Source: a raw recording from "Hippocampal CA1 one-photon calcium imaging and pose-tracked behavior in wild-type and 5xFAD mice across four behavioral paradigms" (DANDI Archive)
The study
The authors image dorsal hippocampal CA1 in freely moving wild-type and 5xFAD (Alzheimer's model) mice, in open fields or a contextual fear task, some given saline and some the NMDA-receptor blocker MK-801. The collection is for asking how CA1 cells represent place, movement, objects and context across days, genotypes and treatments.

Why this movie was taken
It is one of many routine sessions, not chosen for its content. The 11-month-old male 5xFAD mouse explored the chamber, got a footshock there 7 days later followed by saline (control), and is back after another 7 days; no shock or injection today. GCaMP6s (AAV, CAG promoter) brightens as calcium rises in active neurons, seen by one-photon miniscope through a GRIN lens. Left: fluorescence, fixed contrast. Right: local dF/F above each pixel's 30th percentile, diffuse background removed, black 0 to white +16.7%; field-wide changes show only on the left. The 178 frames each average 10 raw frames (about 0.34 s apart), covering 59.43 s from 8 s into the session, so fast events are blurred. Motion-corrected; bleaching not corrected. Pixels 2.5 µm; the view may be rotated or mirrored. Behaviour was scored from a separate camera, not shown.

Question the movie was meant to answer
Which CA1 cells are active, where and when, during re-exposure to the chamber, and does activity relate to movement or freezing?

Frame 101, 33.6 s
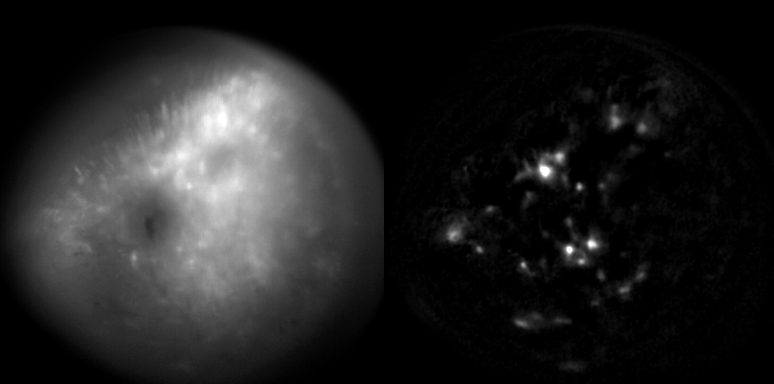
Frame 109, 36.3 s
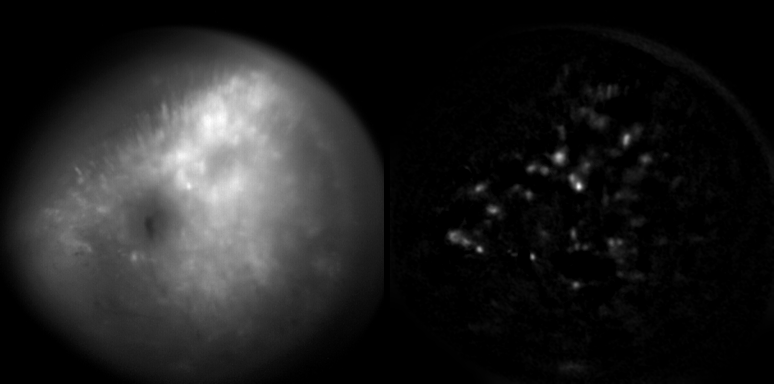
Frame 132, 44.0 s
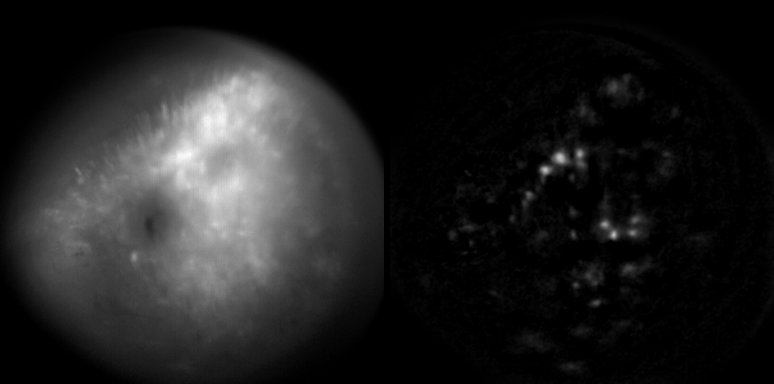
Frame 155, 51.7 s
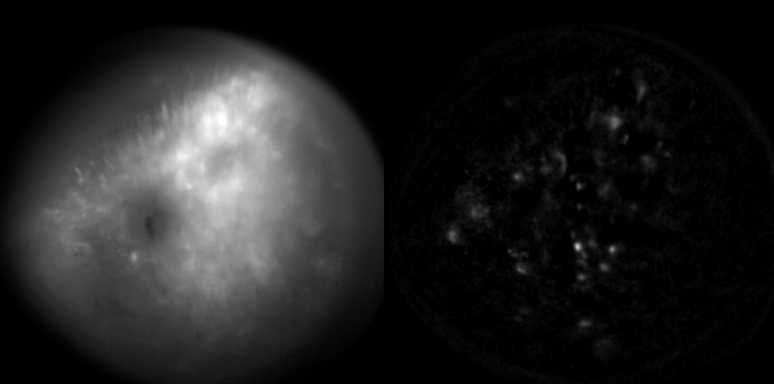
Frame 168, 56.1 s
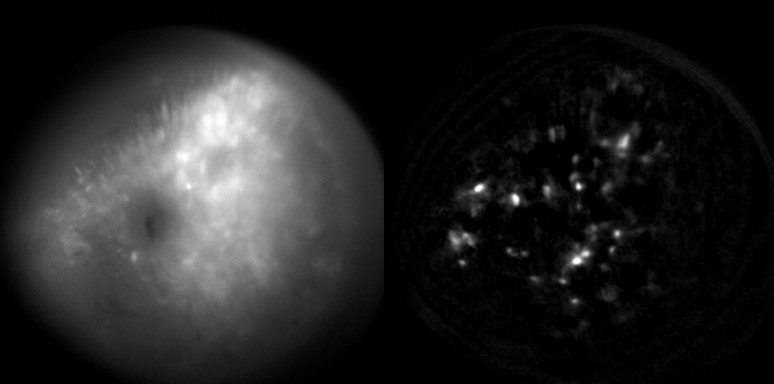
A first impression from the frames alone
Two CA1 groups take turns at eleven successive breaks in freezing. From 33 to 58 s the active set flips at each pause: the upper central group near 33.9, 42.6, 47.3 and 52.4 s, the higher group near 35.6, 40.3, 45.0 and 49.7 s. The notes say membership came from the first 30 s, so the later alternation was not built in. Known: CA1 cells are tuned to place and heading. Inference: the mouse scans between two headings or places while otherwise frozen, so CA1 holds two discrete states in a nearly immobile animal. Rival: a posture-linked focus change brings different cells into view.

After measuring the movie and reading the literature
Two cell groups alternate between eleven freezing bouts
In one episode in one Alzheimer's-model mouse, two intermingled groups of hippocampal cells lit up in turn around eleven successive freezing onsets, possibly because the mouse was swinging its head between two poses, which could not be checked here.

The test that would settle the cause, head angle and position from the behaviour camera, could not be run. What follows is one episode in one mouse, and it did not repeat in any of four other testable movies or earlier in this clip.

In the last 26 s the mouse is scored as freezing in eleven listed bouts separated by movements of under a second or so. The first reader thought two groups of CA1 cells took turns. They do, at 11 of 11 onsets: among 1,024 possible splits of the pauses the best is exact alternation. Correcting for having chosen this window gives p=0.0005, whatever reasonable indicator decay is assumed. Each pause can be classified from non-neighbouring pauses, and groups defined from the first 32 s alternate the same way later. Of 132 cell-like spots, 49 pass a statistical test, but only 22 (14 and 8) are strong and free of background-subtraction effects. The groups are interleaved in the tissue, not one above the other. The turn at 37.4 s is weak.

The lead cells rise by 6-24% at all but that break and decay like calcium signals. Small shifts change them by 0.3% or less and moderate blurring by about 1%, so focus or motion is a poor explanation for the strong cells. Frame averaging and the short excerpt cannot create anti-phase events seconds apart, though the excerpt may make the pattern look more typical than it is.

Static tissue sits 0.11 px apart sideways in the two kinds of pause (p=0.013), and separate halves of the field agree. Group balance follows this displacement even in the first half (r=0.42). The likeliest account is a mouse swinging its head between two poses, with CA1 responding to direction, view or turn. Alternation is then a consequence of the movement. Against this, two of eleven pauses have the wrong displacement sign, vertical displacement shows no difference, and the pause-by-pause match before the episode is absent for the same axis.

The stronger claim of two held states in an immobile animal is not shown. Estimated input begins before scored freezing and peaks near its onset; whether some continues depends on the assumed decay constant.

Hippocampal responses to head moves without travel are known, most closely in chickadees and marmosets, and mouse CA1 is tuned to heading. Only the setting, alternation between freezing bouts, is new as far as I found. The dataset record shown does not report it. No link to fear memory or 5xFAD was tested.

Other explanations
1. Pose-linked focus or lateral shift (about 0.07). For: displacement does differ; faint ROIs could be affected. Against: 0.2 px shift changes lead cells by at most 0.31%, and 1.5 px extra blur by -0.35 to -1.1%, versus rises of 6-24%; blur does not differ between pause types (p=0.88). This blur model does not cover every change of focal plane.
2. Sustained heading or place states through each pause (about 0.15). For: group identity stays readable, and with a 0.8 s decay constant about 0.3 of peak input remains at 1.4-1.7 s. Against: with 1.8 or 3 s it is about 0.1 or less. The lead H cell's fitted decay is about 0.9 s late in the clip, so sustained input cannot be excluded.
3. Internally generated alternation independent of posture (about 0.1). For: scored freezing, and 2 of 11 pauses have the wrong displacement sign. Against: movement-time onset and displacement link.
4. Chance or selected window (about 0.02): familywise p=0.0005.
5. Other, including amyloid-related hyperactivity or self-motion and posture signals without direction tuning (about 0.06): not tested against wild types beyond one MK-801 mouse.

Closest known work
Nearest: PMC12356099 (opened, passages). Chickadee hippocampal place cells fire with gaze at places, timed by head saccades. Same: hippocampal responses at head moves without travel. Differs: bird, electrophysiology, tracked gaze, many targets, sub-second saccades, no fear.

PMC11093997 (opened, passages): stationary marmosets shift head-gaze; hippocampal cells show view and head-direction selectivity and modulation by rapid head movements. Differs: primate, no freezing or two-pose alternation.
PMC6536526 (opened, passages): mouse CA1 heading tuning, citing earlier head-direction tuning. Differs: movement heading, not freezing.
PMC13400744 (opened, passages): mouse CA1 coding in immobility, modulated by facial movement. Differs: head-fixed.
PMC3841182 (opened, passages): transient CA1 fear-memory traces in freezing and non-freezing states. Differs: not pose-linked.
PMC12405281 (opened, passages): miniscope imaging in 5xFAD fear conditioning; no alternation in the passages read.
PMC8991198, PMC7619080 (not opened, abstracts): parahippocampal angular-speed cells; left-right theta sweeps at theta-cycle scale.

Left as new: only the setting, a run of 11 alternating CA1 responses between freezing bouts in a mouse. Ten searches of open papers cannot show it is unreported.

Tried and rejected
Could processing make it? The right panel's baseline and background subtraction were avoided by measuring the left panel, and the 22 strict ROIs survive without an annulus. Averaging 10 frames blurs timing to 0.34 s but cannot create anti-phase events seconds apart; it does limit the claim about when input starts. Residual motion after rigid correction is too small. The 60 s excerpt could exaggerate how typical this is; the rest of the 5 min session was not seen.

Rejected: onset-minus-baseline vectors build in negative lag-1 correlation. The unmasked displacement estimate was replaced. The bright rim arc is not used, as vignette displacement does not separate the groups.

Against or null: all 20 pauses together, raw p=0.099 (deconvolved 0.005); same spacing laid over 0-33 s scores at most 0.04 versus 0.43; four other movies null. Displacement-activity Mantel, main movie, all pauses: x p=0.0005, y p=0.22, both p=0.004. Others, x then both axes, uncorrected: same mouse S1 0.68, 0.26; F01 0.06, 0.07; F34 0.03, 0.02. The earlier 'near zero by 1 s' claim is narrowed: it depends on the decay constant.

